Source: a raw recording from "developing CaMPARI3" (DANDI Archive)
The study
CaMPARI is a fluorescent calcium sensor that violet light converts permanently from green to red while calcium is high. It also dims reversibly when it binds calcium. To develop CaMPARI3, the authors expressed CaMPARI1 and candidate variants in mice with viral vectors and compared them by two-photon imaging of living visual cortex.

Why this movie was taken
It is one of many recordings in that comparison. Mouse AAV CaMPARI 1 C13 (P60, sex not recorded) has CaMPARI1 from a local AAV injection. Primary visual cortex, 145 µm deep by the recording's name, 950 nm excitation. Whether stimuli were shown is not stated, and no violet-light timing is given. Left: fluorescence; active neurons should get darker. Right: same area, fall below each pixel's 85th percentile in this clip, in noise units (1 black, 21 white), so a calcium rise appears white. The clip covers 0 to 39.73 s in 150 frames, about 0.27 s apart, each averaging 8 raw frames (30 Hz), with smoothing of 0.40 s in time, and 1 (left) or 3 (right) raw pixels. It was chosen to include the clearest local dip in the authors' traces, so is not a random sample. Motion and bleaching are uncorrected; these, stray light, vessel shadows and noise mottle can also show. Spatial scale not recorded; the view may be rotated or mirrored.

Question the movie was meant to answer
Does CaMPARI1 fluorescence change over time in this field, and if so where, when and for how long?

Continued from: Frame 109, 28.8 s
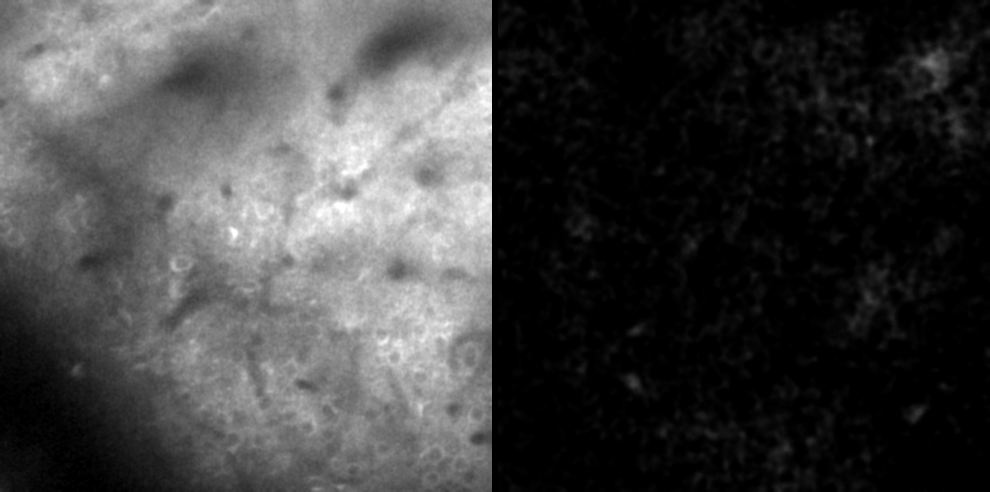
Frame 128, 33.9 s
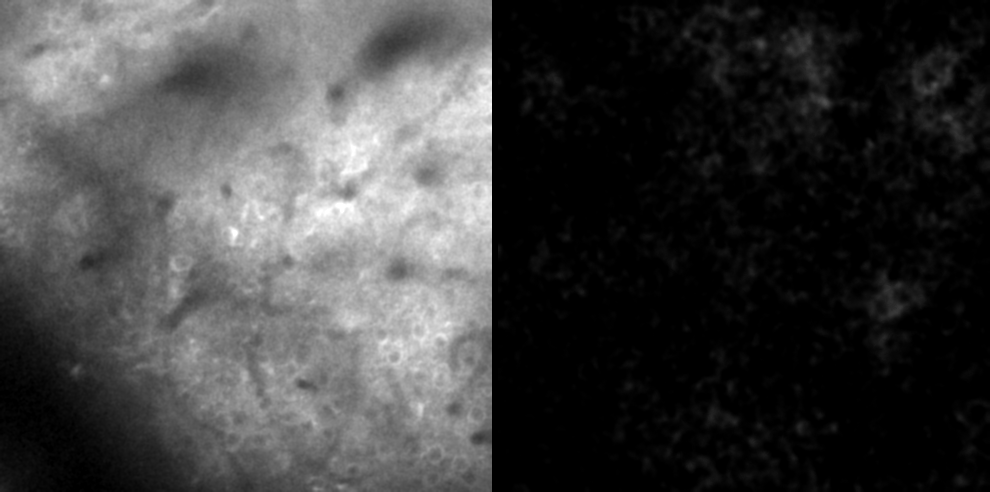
A different neuron now takes a brief calcium load while the earlier dominant cell rests, and it has done so before. At the edge of the bright ringed cluster, the same neuron that dimmed around 6.4 s begins to dim at about 29.5 s and is the strongest dip in the field by 30.4 s, peaking near 30.7 s at about 15% below its surroundings, as its bright crescent of cytoplasm again disappears. It is much weaker by 31.5 s, and a faint tail lasts to about 34 s. This fast rise and slower fall suggests a short spike burst, with pumps and slow sensor unbinding setting the decay.

Its two responses are about 24 s apart, twice the spacing of the shared dips, and this one starts about 7 s after the last shared onset, when the dominant neuron's ring is bright again. The cell may therefore follow the same clock at a different phase, skipping the cycle between, or may simply have fired spontaneously twice.

The two sites lingering at 28.8 s nearly clear by 29.6 s. A small site in the far upper tissue appears at 30.4 s but blurs into its surroundings by 31.5 s. The diffuse patch above the ringed cluster predates and outlasts the soma's response, so that cell's burst does not explain it. Weak dips in the upper tissue also persist. Sustained neuropil activity is possible, but slow drift or bleaching fits their duration better.

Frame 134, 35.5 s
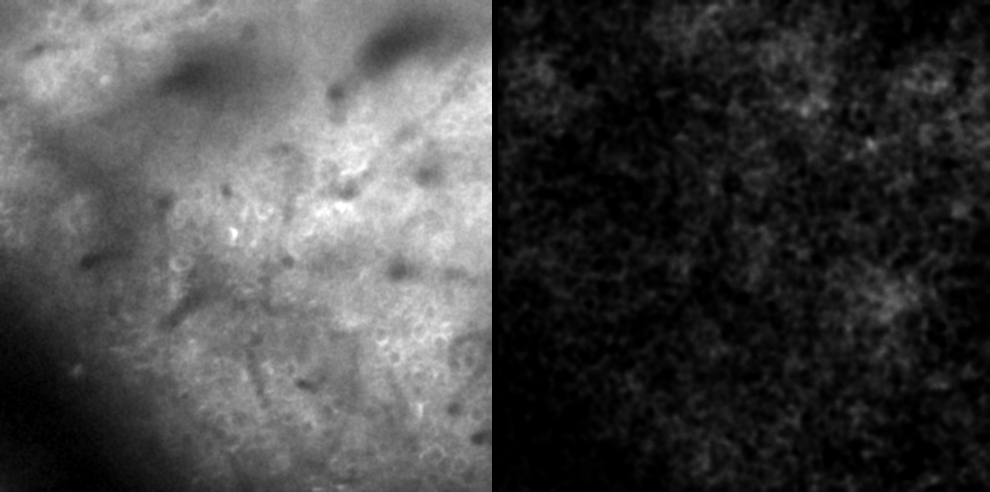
A shared, diffuse dip returns across the cortex after a short lull. Most neuropil stays within about 1 to 2% of its low-calcium level until 34.7 s; dimming then spreads from about 34.8 s and grows quickly through 35.5 s. Similar broad onsets came at about 10.8 and 22.9 s, so the spacing is 12 s to within about 0.2 s. Such regularity points to an external repeat, probably a visual stimulus driving synaptic calcium entry into many dendrites and axons. Other recordings in this dataset, including one made during visual stimulation in another mouse, dim at nearly the same point of a 12 s cycle counted from the start of recording, which a private network rhythm would not predict. Related CaMPARI1 work used 4 s drifting gratings with 4 or 8 s of grey between them (PMC9871923). No stimulus log accompanies this file, and the cell rings also soften by 35.5 s, so a recurring focus shift may add to the dip.

The patch above the ringed cluster starts earlier, gaining fine radiating texture from 34.7 s and then widening. This growth is faster than bleaching alone would give, and fits local neuropil recruitment or tissue movement. A tiny site in the bright upper tissue sharpens from 34.7 s, perhaps a dendrite or small process. The earlier dominant neuron is only just beginning to dim.

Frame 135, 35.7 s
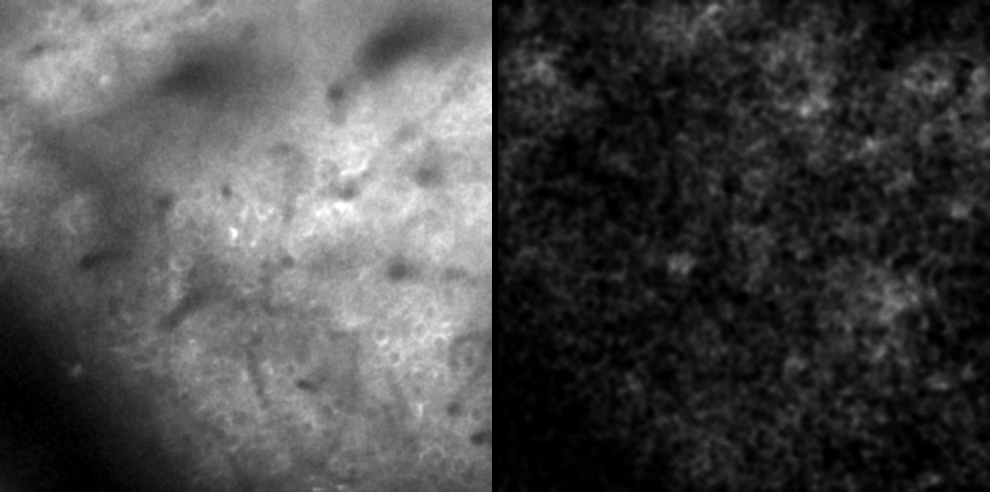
The earlier dominant neuron probably begins a fourth calcium rise. Its site beside the vessel was barely above background at 35.5 s; by 35.7 s it is a compact, soma-sized dip, and its CaMPARI1 ring looks fainter. Renewed spiking probably lets calcium enter faster than it is cleared, though one frame step cannot show whether a full load will follow.

The timing adds to the case for a shared drive. This cell starts to dim about half a second after the diffuse dip, at about 35.3 s, just as it did at about 11.3 and 23.3 s, so its onsets are 12 s apart. A repeated visual stimulus could engage neuropil first, through incoming axons and dendritic synapses, and then bring this neuron to spike. A recurring focus shift could still add to the broad part, but would less easily single out this soma.

The diffuse dip keeps deepening, the patch above the ringed cluster persists, and a small site near the cluster becomes clearer, perhaps another cell or dendrite.

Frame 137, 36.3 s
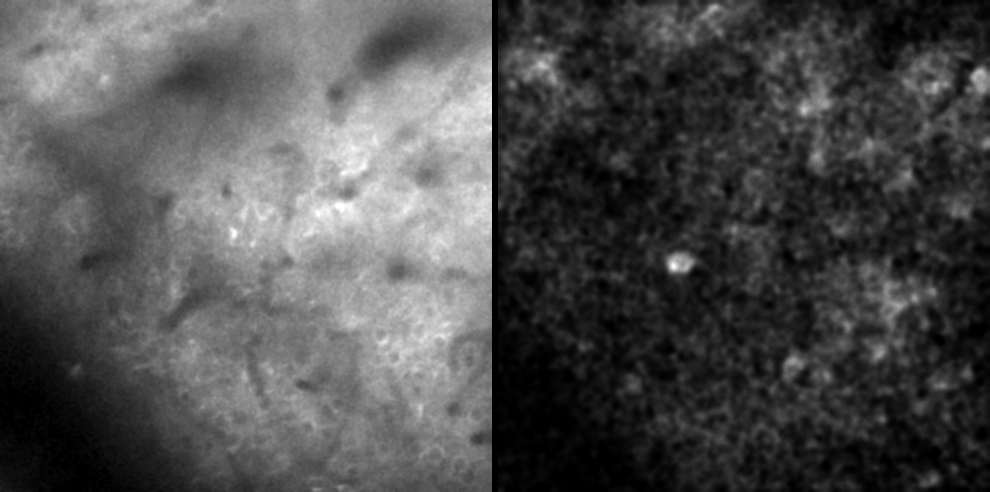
The earlier dominant neuron does enter a fourth full calcium rise. Its soma-sized dip beside the vessel strengthens at each step through 36.3 s and becomes the strongest in the field, while its CaMPARI1 ring fades further. Calcium is probably entering through spike-opened channels much faster than pumps remove it, with no plateau yet. Its bright partner shows only a faint spot by 36.3 s, so it again lags or responds weakly.

Other probable cells join. One soma-sized site beside the lower ringed cluster sharpens toward a ring, as expected for dimming in cytoplasm around a nucleus. Another, in the far upper tissue at the field edge, goes from faint to clear by 36.0 s and strengthens, though tissue movement at that edge is possible. Small sites in the bright upper tissue also emerge, perhaps dendrites.

The diffuse dip deepens too, to about 6% below baseline, the lowest so far, against about 4% in the earlier shared episodes. The dominant cell dims about three times as much, so shared input may be driving selected cells more strongly than neuropil. The tissue also shifts and softens slightly, which may exaggerate the broad dip but would not easily produce the soma's.

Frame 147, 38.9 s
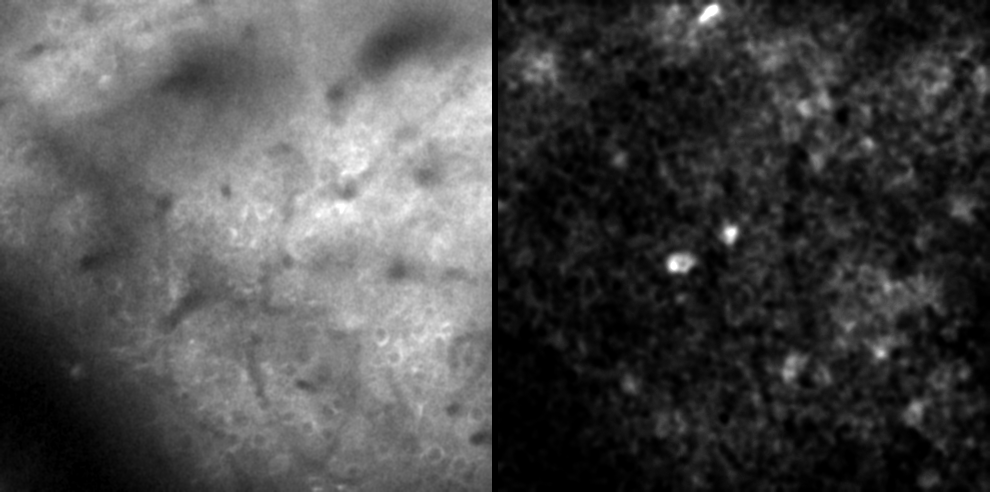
The shared episode holds for about two seconds, with a few cells standing well above it. The dominant neuron's fourth load strengthens until about 36.8 s, then stays near a plateau at about 22% below baseline; by 38.9 s its dip shows a fainter centre and has begun to weaken. Calcium entry and clearance are probably close to balance until then.

Its bright partner is recruited about a second later: faint at 36.8 s, strong by 37.6 s and still high at 38.9 s, with its CaMPARI1 spot visibly dimmed, so its response was late rather than weak.

An elongated site in the far upper tissue also climbs from about 37.1 s to become one of the strongest dips. A bright, narrow process there fades from view, so it is probably a dendrite or a soma seen edge-on, although movement there is possible. A bright site among the lower ringed cells dims by about 37.6 s.

The diffuse dip stays near its deepest until about 38.4 s and only then begins to ease, together with the dominant neuron. A drive lasting about four seconds from the 34.8 s onset would fit. The tissue is slightly shifted and soft in the same interval, so weak new sites are less certain than the strong ones. The edge-of-field soma reported earlier partly recovers.

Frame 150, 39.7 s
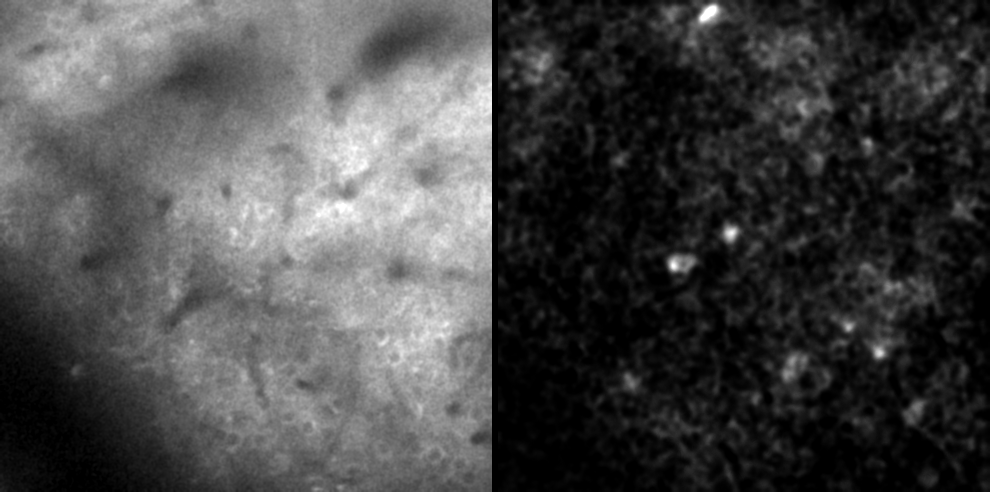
The dominant neuron has probably begun clearing its fourth calcium load, but the clip ends first. Its dip weakens from about 22% to 18% below baseline between 38.4 and 39.7 s while keeping its ring form, suggesting that pumps and sensor unbinding now just outpace entry. About 4 s after onset, this timing resembles its second and third loads, though the full recovery is not seen. Its later-recruited partner stays high, easing only by 39.7 s. The elongated site in the far upper tissue remains strong, so its calcium, or local movement there, outlasts the shared onset.

The neuropil now recovers as well, most clearly in the patch above the ringed cluster, while compact sites among the ringed cells persist. This separates selected cells from the diffuse dip, though slight refocusing may help the background recover.

Overall, CaMPARI1 dims repeatedly and reversibly in single cells here, mostly for about 2 to 5 s at a time. The regular 12 s spacing of the shared dips, matched in phase by other recordings of the dataset, is best explained by a repeated visual stimulus, although this file does not record one.

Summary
CaMPARI1 fills the cytoplasm of these cortical neurons, making many look like rings around dark nuclei. When spiking admits calcium, the sensor binds it and dims, then brightens as calcium is cleared and unbinds. One neuron beside a short vessel segment did this four times, dimming by about 19 to 22%. It was already dimmed at 0 s, was deepest near 2.5 s and mostly recovered by 5.1 s. It then began to dim at about 11.3, 23.3 and 35.3 s; the second and third loads lasted 4.4 and 4.1 s at half depth, and the fourth had barely begun to recover at the end.

Other probable cells joined selectively. A soma beside the ringed cluster and a site at the far upper edge dimmed only from about 11.5 to 16.5 s. One neuron at the edge of the ringed cluster responded briefly twice, near 6.4 and 30.7 s. The dominant neuron's bright partner dimmed strongly near 14.7 s and again after 37 s. Diffuse dips of about 4 to 6% were under way at 0 s and began again near 10.8, 22.9 and 34.8 s, with quieter tissue between. These suggest shared input, but focus or brightness shifts could contribute.

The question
Yes: CaMPARI1 fluorescence changes over time here, most clearly in single cells. The movie answers this clearly for the dominant neuron, whose dip is strong at 0, 14.7 and 39.7 s and just starting at 23.7 s. Its ring is restored at 8 and 33.9 s, showing reversibility. Most cellular dips lasted roughly 2 to 5 s, some with slower tails; slow calcium release from CaMPARI1 (PMC6202339) may lengthen them. The soma beside the ringed cluster is clearest near 14 s.

The answer is only partial for neuropil and slow patches. The diffuse dips are regular in time, but they lower most of the field by a similar fraction, and the tissue softens slightly during them, most in the last one. The movie does not measure spikes, record a stimulus, or compare CaMPARI variants.

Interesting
1. The shared dips start 12 s apart to within about 0.2 s, and the dominant neuron follows each of the three onsets seen by about half a second. Recordings from other mice, including one made during visual stimulation, fall at nearly the same phase of a 12 s cycle counted from the start of recording. A repeated visual stimulus is therefore the likely drive; related CaMPARI1 work used 4 s gratings with 4 or 8 s of grey (PMC9871923). The spacing is secure, the stimulus an inference. Stimulus logs and a calcium-insensitive marker for focus would test it.

2. Different cells join different episodes. The dominant neuron responds every time; its partner responds strongly in the second and fourth, weakly in the third and not detectably in the first; the soma beside the cluster responds only in the second. When the partner responds it lags the dominant neuron by about 0.7 to 1.3 s. If the stimulus changed direction from cycle to cycle, this could be broad versus narrow direction tuning. The selectivity is fairly sure, the tuning a guess, and the faint bridge between the pair unproven. Repeated trials with known directions would test it.

3. The neuron at the edge of the ringed cluster dims twice, 24 s apart, each time about 7 s after a shared onset (the first inferred from the 12 s cycle), while the dominant neuron is recovering or rests. It may respond late to particular stimuli, or fire spontaneously; two events cannot decide. The location match is sure, the cause a guess. Longer recordings, dark periods and locomotion tracking could separate these.

